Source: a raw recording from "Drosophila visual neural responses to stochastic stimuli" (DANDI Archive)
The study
The authors altered ion channel expression in single neuron types of the fly's motion-detection circuit and asked how the timing of excitatory and inhibitory inputs sets the speed tuning of motion detection. Direction-selective T4 cells (light edges) receive excitation from Mi1 and Tm3 and inhibition from Mi4 and the amacrine cell CT1.

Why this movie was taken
It is one of many recordings collected to measure visual responses of single cell types in control and manipulated flies. This living female Drosophila carries RNAi against the glutamate-gated chloride channel GluCl in Mi1. Mi1 neurons in the optic lobe express GCaMP6f (brighter when calcium rises), imaged by two-photon at 930 nm. One fluorescence panel in grey; no structures are labelled. The clip is an excerpt, 0 to 59.69 s, 195 frames, each averaging 4 raw frames (about 0.31 s per frame, from a stated 13 Hz; the file header also says 3 Hz, taken to be an error). Averaging hides faster changes. Light smoothing, fixed contrast, scale not recorded, orientation possibly rotated or mirrored. Frames appear already motion-corrected, so jumps or black margins may occur; bleaching is uncorrected. Horizontal stripes or uniform background flicker are probably stray stimulus light. The session used visual stimuli, but what was shown, and when, is not stored for this clip.

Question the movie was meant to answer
How does calcium in Mi1 neurons with GluCl knocked down vary over time during a visual-stimulus session?

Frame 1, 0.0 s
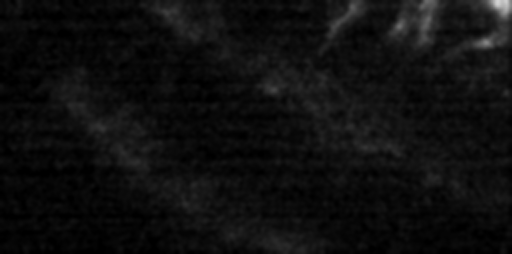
Mi1 neurons repeat once per visual column across the fly's medulla, each sending a fibre inward with arbors stacked in particular layers. Light increments excite them in normal flies. In other work, the lamina neuron L1 releases glutamate onto Mi1, where GluCl passes chloride and inhibits the cell; brightening hyperpolarises L1, glutamate falls, and Mi1 depolarises. Mi1 then excites T4 dendrites in the innermost medulla, supplying part of the fast excitation that T4 weighs against Mi4 and CT1 inhibition. Knocking down GluCl in Mi1 removes much of this direct sign-inverting step, but it need not silence the cell: elsewhere, Mi1-specific GluCl RNAi left responses to light increments present and not significantly different from controls, so parallel inputs can carry them [PMC6845231].

At this moment GCaMP6f reports low calcium across most Mi1 processes. Two faint, roughly parallel bands cross the tissue and are probably neighbouring layers of Mi1 arbors, with a few slightly brighter patches that may be terminals of individual columns. The much brighter branching strands at one edge could be Mi1 neurites or autofluorescent trachea, so their brightness alone cannot be read as activity. One frame cannot separate resting calcium from differences in indicator expression or focus, and the stimulus state is unknown. This is therefore a dim baseline against which to judge later changes.

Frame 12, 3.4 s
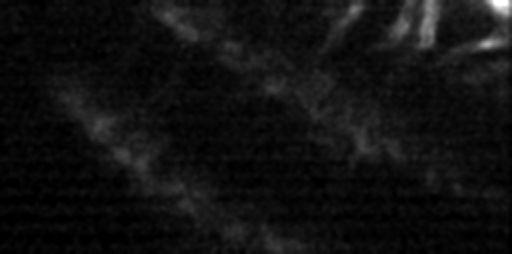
Mi1 neurons undergo a strong shared calcium rise at the end of this interval. They fade slightly to about 2.2 s, then GCaMP6f in both arbor layers roughly doubles by 3.4 s, and patches that may be single-column arbors stand out along both bands. Both layers belong to the same cells, so depolarisation spreading along each neurite and opening voltage-gated calcium channels would raise them together. A light increment reaching many columns could drive this through residual GluCl or parallel inputs, but the stimulus is unknown. Striping is still present as the rise begins, so it does not wait for the striping to stop.

The edge strands brighten by a similar factor. That is expected if they are Mi1 neurites, which would share the calcium of the arbors they feed, but tissue shifting through the focal plane could also brighten them. The dark tissue between the layers gains far less, which argues against stray light. Nearly every stretch of both layers gains rather than some gaining while others lose, which favours calcium over refocusing; this single rise says little about the knockdown.

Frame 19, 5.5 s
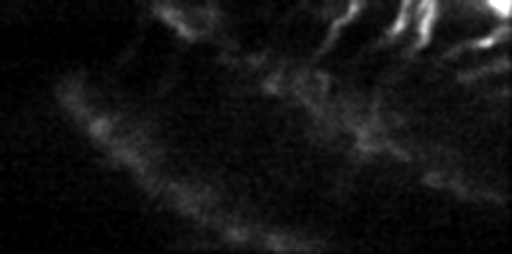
Mi1 calcium climbs further and stays high for two seconds, making this a sustained shared rise rather than one brief transient. With a short dip near 4.9 s, the farther layer gains roughly another quarter and the nearer one about 40%, reaching their highest levels so far at 5.5 s. A single GCaMP6f transient should have largely decayed, so Mi1 is probably held depolarised, or its columns are activated one after another while calcium keeps entering.

The gain is uneven in a way that looks columnar. A compact patch near the outer end of the farther layer and a streak at the outer end of the nearer layer both reach about four times their level in the early trough. They fluctuate together, as two arbors of the same Mi1 columns would. The edge strands brighten too, and finer processes can be followed from them into the nearer layer, so they are probably Mi1 neurites sharing the calcium rise. Some refocusing cannot be excluded, because the strands change outline between frames.

Striping weakens after 3.7 s, once the rise is well under way, so that change in stimulus light did not start it. With the stimulus unknown, nothing here measures the effect of GluCl loss.

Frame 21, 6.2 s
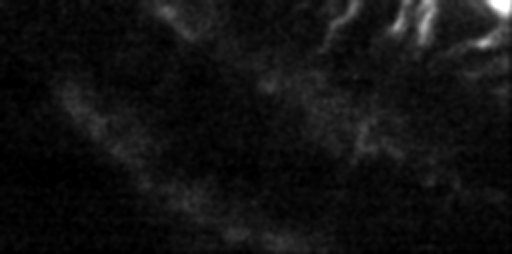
Mi1 calcium falls from its peak, with both arbor layers losing about 30% of their signal over 0.7 s. As Mi1 repolarises, calcium channels close, pumps clear calcium, and GCaMP6f would dim at about this speed. The edge strands lose only about a fifth, so the arbors fade more than simple loss of focus in the whole tissue would predict. The dark tissue brightens at 5.8 s as the arbors fade, so less stray light is not the cause.

The columns do not fall together. The compact patch near the outer end of the farther layer and the streak at the outer end of the nearer layer both lose about half their signal, as arbors of the same Mi1 cells would, while the outermost tip of the farther layer keeps its own. Different columns repolarising at different times would redraw the pattern in this way. Movement probably adds to it, since a ring-like patch in the nearer layer dissolves and one thin strand shortens. The fall could follow the end of a stimulus or simply waning drive, and nothing here isolates GluCl loss.

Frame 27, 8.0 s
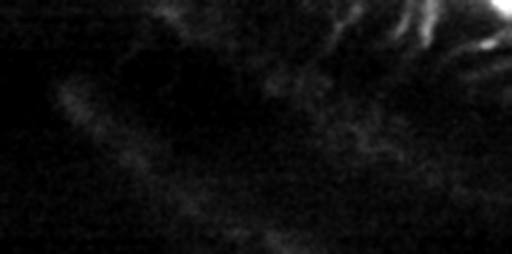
Mi1 calcium keeps declining across most columns while a few at the edge of the field become more active. Both arbor layers end nearly a quarter below their 6.2 s level, apart from a brief rebound at 6.8 s. The outermost tip of the farther layer does the opposite: it brightens to 6.8 s and stays high to 7.7 s while the compact patch beside it fades. Neighbouring columns peaking two or more seconds apart is expected if their Mi1 cells receive different drive. A shift in focus or in stray light would hardly dim one patch and brighten its neighbour for a full second.

Movement still contributes, because arbor patches and edge strands sharpen together at 6.8 s and soften by 7.4 s. At 8.0 s the tissue between the layers also darkens in horizontal zones, so less stray light removes part of the final arbor signal.

A very faint process leaves the outer end of the nearer layer at 8.0 s and points toward the other layer. It is probably a Mi1 neurite linking the two arbor levels of one column. Without stimulus timing, neither the decline nor the late columns can be attributed to GluCl loss.

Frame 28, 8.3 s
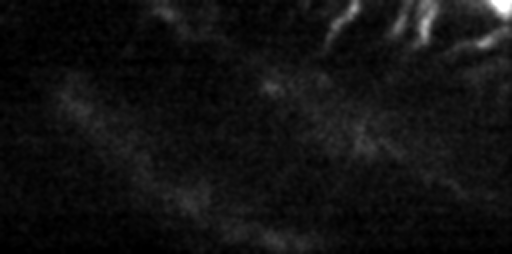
One Mi1 column probably fires a brief calcium transient in this single 0.3 s step, while the population as a whole hardly changes. A compact patch in the nearer layer nearly doubles, and so does the thin edge strand that leads toward it. A patch partway along the farther layer brightens with them. Strand, outer arbor and inner arbor lie in line across the layers, as the parts of one Mi1 neuron would, so a depolarisation spreading along that cell explains all three at once.

Returning stray light does not, because the tissue between the layers lightens broadly whereas these three parts gain far more than their surroundings. Averaged over their length, the two layers rise only 5 to 10%. A small movement could sharpen the strand, but it would not pick out matching arbors at two depths. The dim tissue recovers its background, which supports reading part of the 8.0 s darkening as lost light rather than repolarisation.

The very faint process suggested at 8.0 s is too dim to follow here. A fast response of this kind would show that Mi1 remains excitable despite the GluCl knockdown, but whether light triggered it is unknown.

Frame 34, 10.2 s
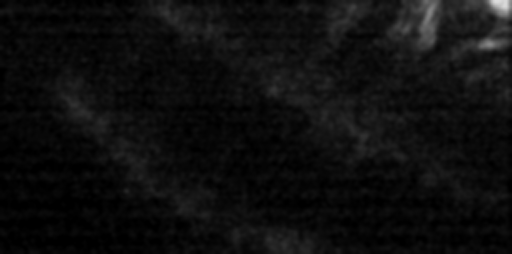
The single-column Mi1 transient fades here while the population shows no shared rise. The compact patch in the nearer layer and the thin strand leading to it return to near their 8.0 s level by about 9.2 to 9.5 s. That is close to the decay expected when channels close and pumps clear calcium after a brief event. The rest of both layers changes little over the same second, which makes defocus a poor explanation for the patch.

Horizontal striping returns from 8.9 to 9.2 s and persists, so the stimulus light probably changes. No sustained response across many columns follows within about a second. Brief or column-by-column responses could still be lost in the averaging and noise, so this is not evidence that GluCl loss silenced Mi1.

The last step is mostly movement: by 10.2 s one edge strand nearly dissolves, and the thickest broadens and looks partly doubled, as if the brain moved during the averaged frame. Muscle contraction could cause this, though none is visible.

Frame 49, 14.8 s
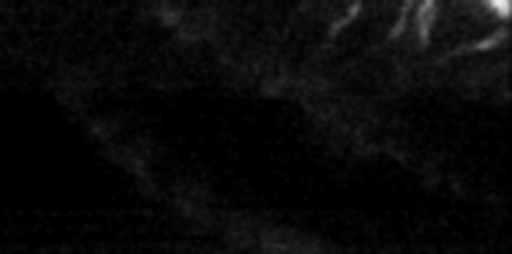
Mi1 calcium drifts slowly down to a low resting level, with no shared rise in the interval. After background light is discounted, both arbor layers still lose a fifth to a third of their signal between 10.2 and 14.8 s. The outermost tip of the farther layer falls most, and it lies just beyond the zone that later darkens, so a real local calcium fall is likely there. Pumps clearing calcium after the earlier sustained rise would produce this slow return.

The stimulus light probably changes as this happens. Striping persists to about 13.8 s and is gone by 14.2 s, and at 14.8 s a sharply bounded dark zone cuts straight across both arbors and empty tissue. That pattern means lost background light, so the arbors' dimming inside it cannot be read as repolarisation. If the screen did darken, L1 should release more glutamate, which in normal flies would inhibit Mi1 through GluCl. From so low a baseline, a further fall would be hard to see with or without the knockdown.

The brain probably moves back and forth: the edge strands sharpen by 11.7 s, blur at 12.3 s, and are crisp again by 14.8 s. The compact patch in the nearer layer tightens and spreads with the first of these swings.

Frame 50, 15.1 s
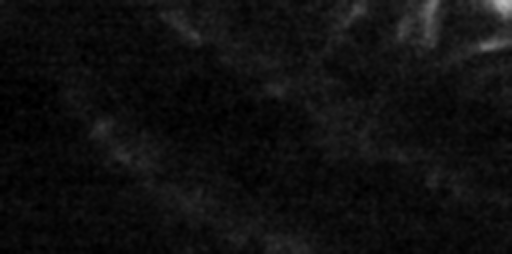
Mi1 calcium may rise in a few columns here, without a rise across the whole population. The compact patch near the outer end of the farther layer and the streak at the outer end of the nearer layer both brighten by more than half in one 0.3 s step. They are probably the two arbor levels of the same columns, so a shared depolarisation would raise both. The farther patch lies in the former dark zone, so returning background light explains part of its gain. The nearer streak lies outside that zone and gains as much, while the edge strands dim, so neither background light nor better focus fits it well.

The change is small and lasts one frame in this interval, so it could still be noise or tissue shift: the strands blur and change angle, and the nearer patch changes outline. The outermost tip of the farther layer stays as dim as at 14.8 s, which leaves a real local calcium fall there possible.

If the screen did brighten, L1 should release less glutamate, and Mi1 could depolarise through whatever GluCl remains or through parallel inputs. Nothing here isolates an effect of GluCl loss.

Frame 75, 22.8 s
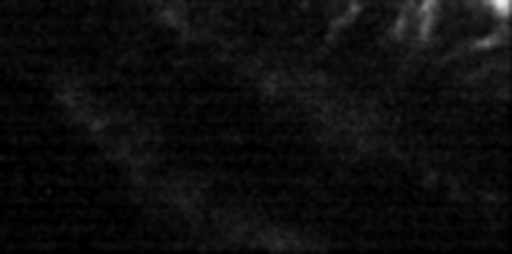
Mi1 neurons may go through a modest calcium rise and fall here, much smaller than the sustained rise that peaked at 5.5 s. Both arbor layers strengthen by 16.3 s, peak about 40% above their quiet level at 16.6 s, stay raised at 17.5 s and fade by 19.1 s, most clearly in the outer part of each layer. A shared depolarisation could raise calcium in both arbor levels, and repolarisation would let pumps clear it.

Background light explains the change poorly: at 16.3 s the tissue between the layers is darker than at 15.1 s although the arbors are brighter. The strands sharpen and brighten during the rise, so refocusing probably contributes, but they stay bright as the arbors fade. They are crisp again at 21.5 s without the farther layer regaining its strength, which makes movement alone less convincing. A tilt of the tissue could still affect the layers differently.

Striping returns by 19.1 s, hinting at changed stimulus light, but without its timing neither a light response nor an effect of GluCl loss can be assigned.

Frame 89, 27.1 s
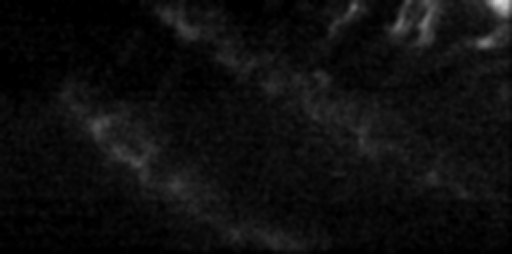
Mi1 neurons probably undergo a shared calcium rise at the end of this interval, a stronger candidate than the one at 16.3 s. Both arbor layers are faint at 23.4 s, recover partly by 24.3 s, then gain most between 25.5 and 27.1 s. The layer farther from the edge strands brightens most, in patches that may be single-column arbors. Such a rise in Mi1's terminals would increase acetylcholine release onto T4.

Stray light does not explain it, because the tissue between the layers does not brighten to match. Refocusing alone fits less well too: the strands are already crisp at 26.5 s, and do not brighten as the arbors gain further. Some movement remains, since a ring-like patch becomes wedge-shaped and one strand loses its tapering end.

Striping has gone by 24.3 s, so stimulus light probably changed, but the main rise comes over a second later. If it is a light response, Mi1 keeps some excitability despite the knockdown; its size cannot be judged without a control.

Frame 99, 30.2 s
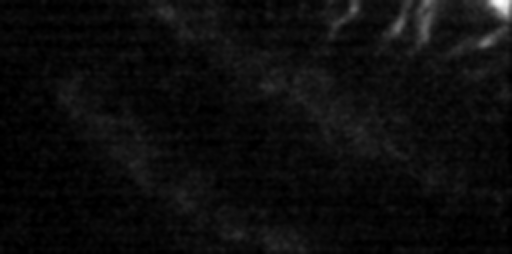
Mi1 neurons complete a shared calcium rise and fall here, strengthening the 27.1 s reading. Both arbor layers gain about another fifth or more to a peak near 27.7 s, when the farther layer is about twice its quiet level. The compact patch in that layer and the outer end of the nearer layer are brightest at about the same time, at roughly four times theirs, as two arbors of the same columns would be. Both weaken by 28.6 s, and both layers are faint by 30.2 s. As Mi1 repolarises, calcium channels would close and pumps clear calcium, reducing acetylcholine release onto T4. The decline takes about two seconds, slower than typical GCaMP6f decay, so calcium probably falls gradually or at different times across columns.

The strands blur slightly at 29.5 s but are crisp again at 30.2 s while the arbors keep fading, so defocus alone fits poorly.

Striping returns at 28.9 to 29.2 s, after the decline begins. It also returned near 9.2 and 19.1 s, which points to a roughly ten-second stimulus cycle. The Mi1 rises are not clearly tied to it: this one came within a stripe-free phase, but the rise before 5.5 s began while stripes were present. How much visual drive remains despite GluCl knockdown therefore cannot be judged.

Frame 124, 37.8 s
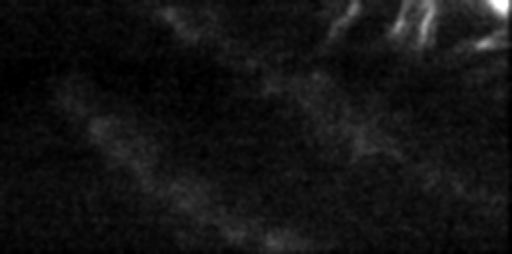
Mi1 neurons probably begin another shared calcium rise late in this interval, strengthening the case for the earlier ones. Both arbor layers stay faint while striping persists to about 33.8 s, creep up from 36.3 s, and take their largest step at 37.8 s. The layer farther from the edge strands again gains most, as if many columns depolarise within a second or two.

Lost background light does not hide the rise: at 36.6 s the tissue between the layers darkens while arbor patches stand out. Some of the 37.8 s brightening on view does come from returning background, but both layers gain beyond it. The strands blur at 32.6 s and are crisp by 36.6 s, so refocusing probably adds too.

Striping has gone by 34.2 s, close to the suggested ten-second cycle, and Mi1 signal rises some two to three seconds later. The dark zone follows the lines of the scan and crosses arbors and empty tissue alike, so it reports when stray light dropped and not where a pattern lay on the screen. Whether this rise is a response to light, and how GluCl loss affects it, remains unknown.

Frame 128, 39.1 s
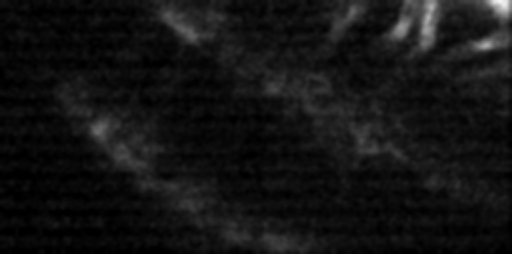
Mi1 calcium climbs well beyond its 37.8 s level, reaching the peak of this shared rise by 39.1 s. Both arbor layers gain about 40% more, even as background light falls unevenly at 38.5 and 38.8 s. The largest step comes at 38.2 s. The compact patch in the farther layer and the streak at the outer end of the nearer layer then nearly double together within 0.3 s, while the edge strands dim slightly. Two arbors of the same Mi1 columns depolarising together explain this better than refocusing, which should have brightened the strands as well. Nearby columns, including the outermost tip of the farther layer, gain much less.

Calcium then stays high for a second, longer than one GCaMP6f transient should last, so entry is probably sustained by continued depolarisation. The strands change outline between 38.5 and 39.1 s, so movement contributes some of the detail.

Striping returns at 39.1 s, as it did near 9.2, 19.1 and 29.2 s, which makes a ten-second stimulus cycle much more likely. Mi1 is near its peak at this return but was at rest or already declining at the earlier ones, so its rises do not keep a fixed phase. Activity despite GluCl knockdown is clear, but its trigger and normal strength are unknown.

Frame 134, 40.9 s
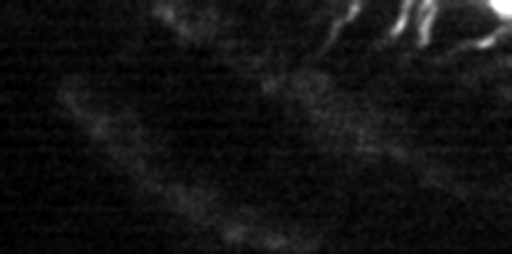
Mi1 calcium holds near its peak to 40.3 s, then starts to fall, and different columns let go at different times. The compact patch in the farther layer declines unevenly from 39.1 s and has halved by 40.9 s, along with much of the streak at the outer end of the nearer layer. A patch midway along the nearer layer instead peaks at about 40.0 s, and the outermost tip of the farther layer is slightly brighter at the end. Staggered repolarisation, with pumps clearing calcium column by column, would spread the population decline over a second or more in this way.

Defocus does not explain the fall. The edge strands sharpen and blur repeatedly, so the brain is still moving, but they end brighter than at 39.1 s while both arbor layers end 20 to 30% dimmer.

Striping becomes weaker and patchy from 40.0 s but remains well above its stripe-free level, so it agrees with a phase of the ten-second stimulus cycle. The high Mi1 signal overlaps the first second or more of this striped phase, so Mi1 activity is not confined to stripe-free phases. Whether the stimulus drives it, and how GluCl loss shapes it, stays unproven.

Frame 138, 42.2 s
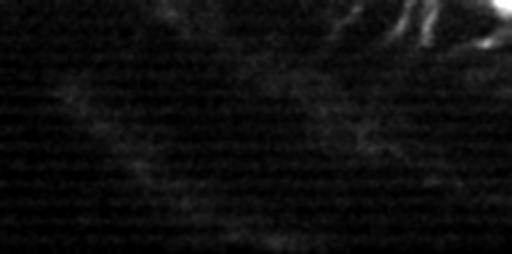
Mi1 calcium continues to fall, with the clearest step late in the interval. Both arbor layers hold roughly their 40.9 s level to 41.5 s, then lose about a third within 0.7 s. As Mi1 repolarises, less calcium would enter and pumps would clear the remainder. The outermost tip of the farther layer brightens sharply at 41.5 s, after the compact patch beside it has gone dim. It did the same late in the first sustained rise, so these columns probably receive separate or later drive. The arbors fade while striping strengthens, so lost background light is a poor explanation for the final step. The edge strands dim almost as much and one shortens by 42.2 s, so movement out of focus could account for part of it, as could falling calcium in the strands themselves.

At 41.5 s a thin process crosses the nearer layer and points toward the other, then blurs. It is probably a Mi1 neurite briefly in focus, linking arbor levels.

Striping weakens at 41.2 s but does not disappear before strengthening again, as expected within one phase of a ten-second cycle. The fall comes midway through that phase and cannot be tied to a stimulus change or to GluCl loss.

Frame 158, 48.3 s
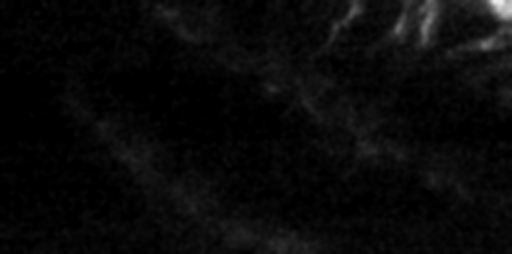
Some Mi1 columns probably go through a modest calcium rise here, without the wide recruitment seen at 39.1 s. Both arbor layers are faintest near 45.2 s and gain roughly 40% by 46.2 s. The gain is concentrated midway along the nearer layer, at the inner part of the farther layer and in the thickest edge strand, which lie in line across the medulla as the parts of one set of Mi1 columns would. The compact patch in the farther layer, prominent in the larger rises, stays near rest. Depolarisation of one group of columns and not another explains that selectivity. Refocusing could also add, because the strands brighten at least as much as the arbors.

By 47.4 s the strands broaden and look doubled, so the brain is moving again and the arbors' softening cannot be read as repolarisation. The same columns remain raised at 48.0 s. At 48.3 s the tissue between the layers is much darker and the arbors drop with it, so that last dip is partly lost background light.

Striping is gone by 44.3 s, about ten seconds after its previous disappearance, in line with a repeating stimulus cycle. The gain follows roughly two seconds later, which allows visual drive despite GluCl knockdown but does not show it.

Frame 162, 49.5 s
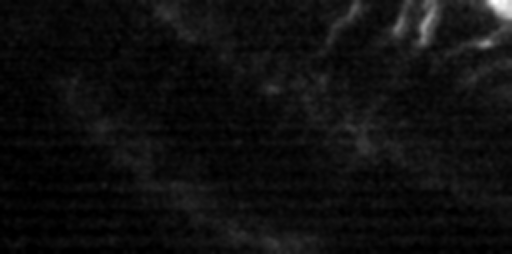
Mi1 calcium shows no shared fall here; instead one column probably produces another brief transient. At 48.6 s the compact patch in the nearer layer doubles, and the thin edge strand leading to it and a patch partway along the farther layer brighten with it. All three are fading by 49.2 s. These are the same parts that rose together at 8.3 s, as one Mi1 neuron's neurite and two arbors would. The background is still very dark at 48.6 s, so stray light cannot produce the rise.

Over the rest of the field, both arbor layers end slightly above their 48.3 s level once background is discounted. They look fainter and more broken at 49.5 s largely because the surrounding tissue has brightened around them, which lowers contrast without any loss of calcium. The strands blur at 49.2 s and are crisp again by 49.5 s, so small movements continue.

Striping returns at 49.2 s, as near 9.2, 19.1, 29.2 and 39.1 s, so a ten-second stimulus cycle is now likely. The striping changes the texture of the background more than its average level, so it need not mean more light. Mi1 gives no clear population response to this return. Neither that nor the single-column event can be linked to GluCl loss without stimulus timing and a control.

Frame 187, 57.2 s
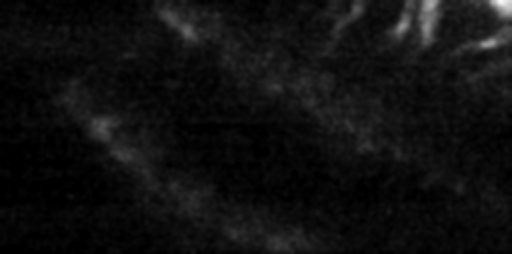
Mi1 neurons undergo another shared calcium rise, fast at its end. Both arbor layers sit at their lowest while striping lasts, recover partly from about 53.8 s, and gain most in the final step to 57.2 s, when the farther layer reaches twice its quiet level. The compact patch of the farther layer and the streak at the outer end of the nearer layer lead: the patch is already raised at 56.6 s, and both exceed three times their quiet level at 57.2 s. They also stood out in the rises peaking at 5.5, 27.7 and 39.1 s. They are probably two arbors of the same Mi1 columns, which are driven more strongly than their neighbours.

The tissue between the layers stays dark, so stray light is not the cause. The thickest strand broadens at 57.2 s and focus may add a little, but the strands as a group gain much less than the arbors from 56.0 s.

Striping has gone by 54.2 s, supporting the ten-second cycle, and the main step comes about three seconds later. Normal Mi1 responds to light increments within a fraction of a second, so the trigger would have to be a later stimulus event or activity not tied to the screen. The rise shows Mi1 excitable despite GluCl knockdown, without showing that light drove it.

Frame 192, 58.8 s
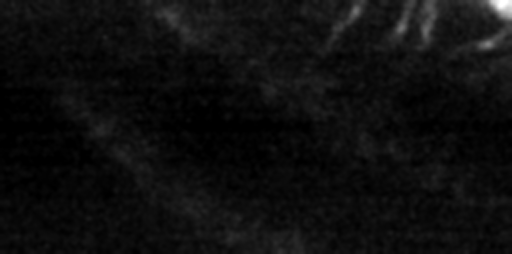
Mi1 calcium falls here, ending the rise seen at 57.2 s. Both arbor layers hold to 57.5 s, then lose about half of their gain in the single step to 57.8 s and are faint by 58.8 s. Measured against their own quiet levels, the two layers fall at the same pace, as arbors of the same neurons should when calcium channels close and clearance continues. The farther layer only seems to fade first because its compact patch stood so far above its surroundings.

Lost background explains some dimming at 58.2 and 58.8 s, but not at 57.8 or 58.5 s, when the tissue between the layers is lighter than before. By 58.5 s the strands are crisp and the compact patch and its partner at the outer end of the nearer layer reappear in place but much dimmer, so defocus alone fits poorly.

The decline begins before clear striping returns, as near 28.6 s, so returning stripes do not trigger it. Repeated rises and falls show that Mi1 stays excitable despite GluCl knockdown, but not how normally.

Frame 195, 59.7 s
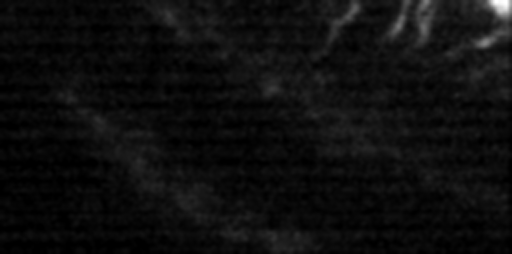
Mi1 calcium stays low here, with no shared rise after the decline that ended by 58.8 s. Both arbor layers remain faint to 59.7 s. The nearer layer looks broader at 59.4 s, but the edge strands are blurred then, so defocus or a slightly different slice explains this better than calcium entry. When the strands sharpen at 59.7 s, one patch in the nearer layer, perhaps a column's arbor, becomes more compact while neither layer brightens along its length.

Striping returns by 59.1 s, the sixth return at nearly ten-second spacing, so a repeating stimulus cycle is very likely. Mi1 again gives no clear population response in the first 0.6 s, although fast or out-of-step column responses could average away. Over the clip, the larger Mi1 rises do not keep a fixed place in that cycle: the first began while stripes were present, and the one at 39.1 s was near its peak when they returned. Mi1 with GluCl knocked down is therefore active, but the link to the stimulus is unproven. Movement and unknown stimulus timing leave the strength and speed of any light response unresolved.

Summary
Mi1 neurons carry visual signals inward, column by column, through the medulla. In normal flies, light increments reduce L1 glutamate release, relieving GluCl inhibition; Mi1 depolarises and excites T4. Knockdown should weaken this direct step, yet in other work Mi1-specific GluCl RNAi left Mi1's responses to light increments not significantly changed [PMC6845231].

Here GCaMP6f reports low calcium in two arbor bands, probably two Mi1 layers. Four shared rises stand out: about 2.5–8 s (peak 5.5 s, the largest), 26–30 s (peak 27.7 s), 37–42 s (peak 39.1 s) and 56–58 s (peak 57.2 s). The farther layer reaches roughly 2 to 2.7 times its quiet level in each. Smaller changes near 16–18 and 46–48 s are less certain. Fades usually take one to three seconds, slower than a single GCaMP6f transient.

Single columns also show themselves. Matching arbors in the two layers, with a strand that is probably their neurite, sometimes brighten together while neighbours do not, as at 8.3 and 48.6 s.

Stripes, probably stimulus light, alternate five seconds present and five absent. The Mi1 rises do not keep a fixed phase with them. Brain movement alters focus and adds to many changes.

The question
The movie answers partly. Mi1 calcium with GluCl knocked down is mostly low, with irregular shared rises lasting two to five seconds, separated by about 11 to 22 s. The evidence is strongest at 38.2 s, when arbors in both layers jump while strands dim and background falls, and at 40.9 s, when arbors fade while strands brighten. Neither focus nor stray light explains both.

The rises are not shown to be visual: the first began while stripes were present, and the third peaked as they returned. In a control fly's recording with the same stripe cycle, Mi1 rose within about half a second of stripe return, two- to threefold or more at three of five returns and more weakly at the others, then faded over about two seconds. No such response appears here. One clip per genotype, unknown and possibly different stimuli, movement and averaging mean this cannot be assigned to GluCl loss.

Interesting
1. The large rises look independent of the stripe cycle. Spontaneous or arousal-linked activity could cause them, or a stimulus the stripes do not report. Confidence: moderate that they are not stripe-locked; low for the cause. Test: align unaveraged single-column traces with the stimulus log and the fly's movements, in control and knockdown flies.

2. The compact patch of the farther layer and the outer end of the nearer layer rise about three- to fourfold or more together in all four rises, beyond the shared signal. They are probably two arbors of the same few Mi1 columns, driven more strongly than neighbours. Confidence: moderate. Test: label single Mi1 cells to trace both arbors, and map each column's receptive field.

3. The outermost tip of the farther layer peaked near 7 and 41.5 s, two or more seconds after its neighbour, though not in the 27.7 s rise. Drive may spread across columns or reach these separately. Confidence: low. Test: record more columns with a calcium-insensitive red marker to exclude tilt.

